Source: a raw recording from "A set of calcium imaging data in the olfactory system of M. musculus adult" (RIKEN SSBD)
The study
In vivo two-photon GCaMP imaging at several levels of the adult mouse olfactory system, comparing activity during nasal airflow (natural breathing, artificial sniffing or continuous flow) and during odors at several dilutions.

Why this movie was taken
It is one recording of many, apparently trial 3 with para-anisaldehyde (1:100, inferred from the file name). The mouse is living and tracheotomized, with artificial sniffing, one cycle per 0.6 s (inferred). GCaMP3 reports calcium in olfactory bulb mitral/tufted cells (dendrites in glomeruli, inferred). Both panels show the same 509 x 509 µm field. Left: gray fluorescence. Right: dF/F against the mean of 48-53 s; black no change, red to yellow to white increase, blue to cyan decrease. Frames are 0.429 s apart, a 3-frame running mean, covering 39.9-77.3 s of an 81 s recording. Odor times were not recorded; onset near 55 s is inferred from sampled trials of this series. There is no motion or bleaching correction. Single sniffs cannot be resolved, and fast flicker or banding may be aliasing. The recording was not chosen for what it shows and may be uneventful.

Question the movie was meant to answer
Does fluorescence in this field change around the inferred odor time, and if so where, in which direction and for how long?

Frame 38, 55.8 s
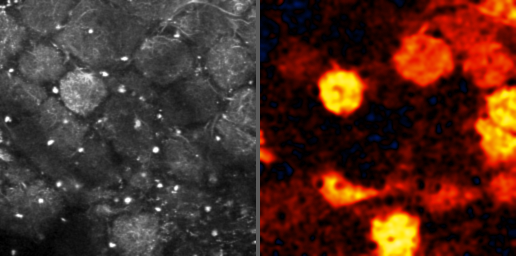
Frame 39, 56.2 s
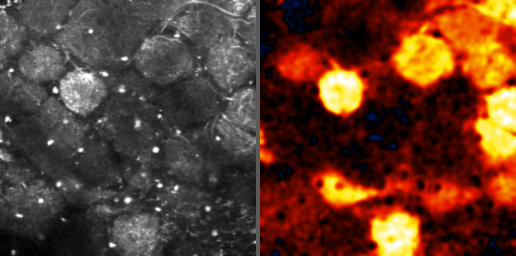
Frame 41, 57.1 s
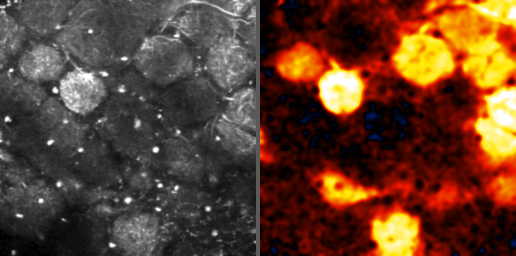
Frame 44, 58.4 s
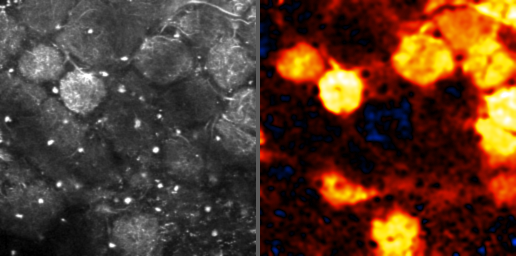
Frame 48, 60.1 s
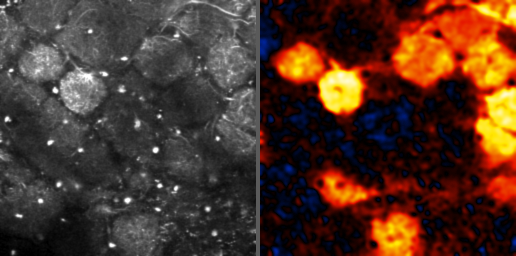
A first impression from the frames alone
One tuft is slow to start and keeps its calcium for over a second after its neighbours lose odor drive. Seen: this glomerulus joins at 55.8 s, peaks near 59.2 s and holds about 45% at 68.3 s, looking if anything brighter than at 67.8 s, while the adjacent round leader, scanned on nearly the same lines, falls to a remnant. It fades only by 72.6 s. Known: calcium clearance alone gives a steady decay, not a plateau. Inference: a plateau at odor end needs continuing or new input, such as a sensitive receptor reading residual odor, slow receptor kinetics, release from presynaptic inhibition, or an offset response. Notes report the same timing in two repeats.

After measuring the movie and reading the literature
One smell unit starts late and fades late
In all three recordings of one mouse field, one glomerulus (smell-processing unit) starts responding about half a second after its neighbours and stays active several seconds after they switch off; slow units like this are already known, and a true "plateau" at odor end is not established.

Mitral and tufted cells send dendritic tufts into glomeruli, each taking input from one kind of odorant receptor. Most responding glomeruli here switch on together near 55 s and off near 67-68 s. The first reader picked one that does neither. In 3 of 3 trials it crosses dF/F 0.1 at 55.6-55.7 s, about 0.6 s after the round leader beside it, and falls back through 0.1 at 72.4-73.1 s, about 4 s after the leader. A blind tile scan agrees: of 77 responding tiles, the only 6 late at either edge were late at both, and all sit in this glomerulus. This is one field in one animal.

What could not be tested: odor at the nose, axon or glutamate signals, other odor durations. The cause is therefore open.

The plateau is weak. In the main movie the signal holds near 0.5 from 67.4 to 69.1 s and ticks up at 68.3 s, but that was chosen after being seen, the other two trials fall through the window, and hold-then-decay predicts a left-out trial no better than decay from odor end. Undoing the frame averaging gives an uptick in the other two trials instead, within what that unstable inversion or sniff aliasing could make. The 3-frame mean blurs edges by about 0.43 s in every glomerulus alike, so it could soften the plateau's shape but not create a 0.6 s or 4 s difference between neighbours.

The wider claim survives in part. Two fast glomeruli with the same reporter decay with time constants of 0.11-0.53 s, this one about 3 s, so continuing drive is likelier than reporter kinetics, unless cells differ. A thin streak elsewhere combines fast rise with slow tail, which warns that they may. Late start plus late end fits a slow process; a sensitive receptor reading leftover odor should start early. Passing the leader through one filter of about 2 s gives the broad shape, but decay is slower than rise in 3 of 3 trials, so that account is incomplete. A patch above turns on at odor end in 3 of 3 trials, but adding its time course helps no more than adding a mistimed copy. A second pulse is neither shown nor excluded.

The phenomenon is known. Glutamate input to mitral/tufted dendrites shows slow rises and slow returns after odor offset that differ by glomerulus (PMC8059884); calcium maps show fast-declining, persistent and slow-rising glomeruli side by side (PMC6397951). The source paper could not be read. What is left is a clean, repeatable example of an established kind, with an over-read detail at odor end.

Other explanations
1) High-affinity receptor reading residual odor: predicts late end but early start; this one started last in 3 of 3 trials, so disfavoured alone (about 7%). 2) Separate off-response at odor end: a patch at (40,8) turns on then in 3 of 3 trials (0.15-0.26 at 67.3-68.8 s). Adding its time course lowers held-out rms from 0.108, 0.069, 0.105 to 0.094, 0.067, 0.083, but the control fails: shifted by +6 frames it does better (0.078 against 0.082), and by -24 nearly as well (0.085), so the gain is not specific. Still possible (about 10%). 3) Slow calcium clearance peculiar to this tuft: would not easily delay the onset by 0.6 s; but the streak at (168,53) has fast rise and slow tail (0.42-0.47 at 67.3-68.8 s, 0.26-0.38 at 70.2-73 s), so slow tails arise by some other route in this field (about 8%). 4) Release from presynaptic inhibition: no initial dip seen at this resolution; not testable here (about 4%). 5) Motion, spill from the leader or averaging: about 1%; far and near halves behave alike while the leader falls.

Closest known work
PMC8059884 (Moran et al. 2021; opened by passages): nearest. Glutamate imaging on mitral/tufted dendrites over repeated inhalations shows prolonged increases that return slowly to baseline after odorant offset and slow facilitating rises, differing between glomeruli for one odorant, with temporal patterns highly correlated with calcium. Different: glutamate and jRGECO1a reporters, 2-4 s odor, other odorants not checked for para-anisaldehyde.
PMC6397951 (Homma et al. 2019; opened): maps glomeruli that decline quickly after a 2 s odor, persist, or rise slowly and peak after offset (Fig. 2 text and caption). Different: GCaMP6f in many neuron types, aliphatic aldehydes.
PMC6597857 (opened by passages): artificial inhalation; mitral/tufted responses later and longer than sensory-neuron input. Different: single inhalations.
PMC8578712 (opened by passages): glutamate drive mostly direct from sensory neurons.
PMC6768483: slow onset depends on region and odor at sensory-neuron level. PMC7073388: decay times compared only between homologous pairs. PMC3578271 (abstract only): juxtaglomerular neurons coding offset.
Left as new: only this odor and this glomerulus, with a late start and late end in the same tuft over a roughly 12 s odor; no new kind of response.

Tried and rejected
Plateau as a real step: unproven; T3-only in averaged traces and no better at predicting held-out trials. Off-patch time course as the missing component: improvement not specific to its timing. Compressed or saturating leader signal, or box input, through a filter: worse than the plain leader. One symmetric filter as a full account: decay tau exceeds rise tau in 3 of 3 trials. Spill, drift, duplicate trials, display scaling: checked and rejected. Bump near 71.3 s: in T1 and T2, not T3, not pursued.

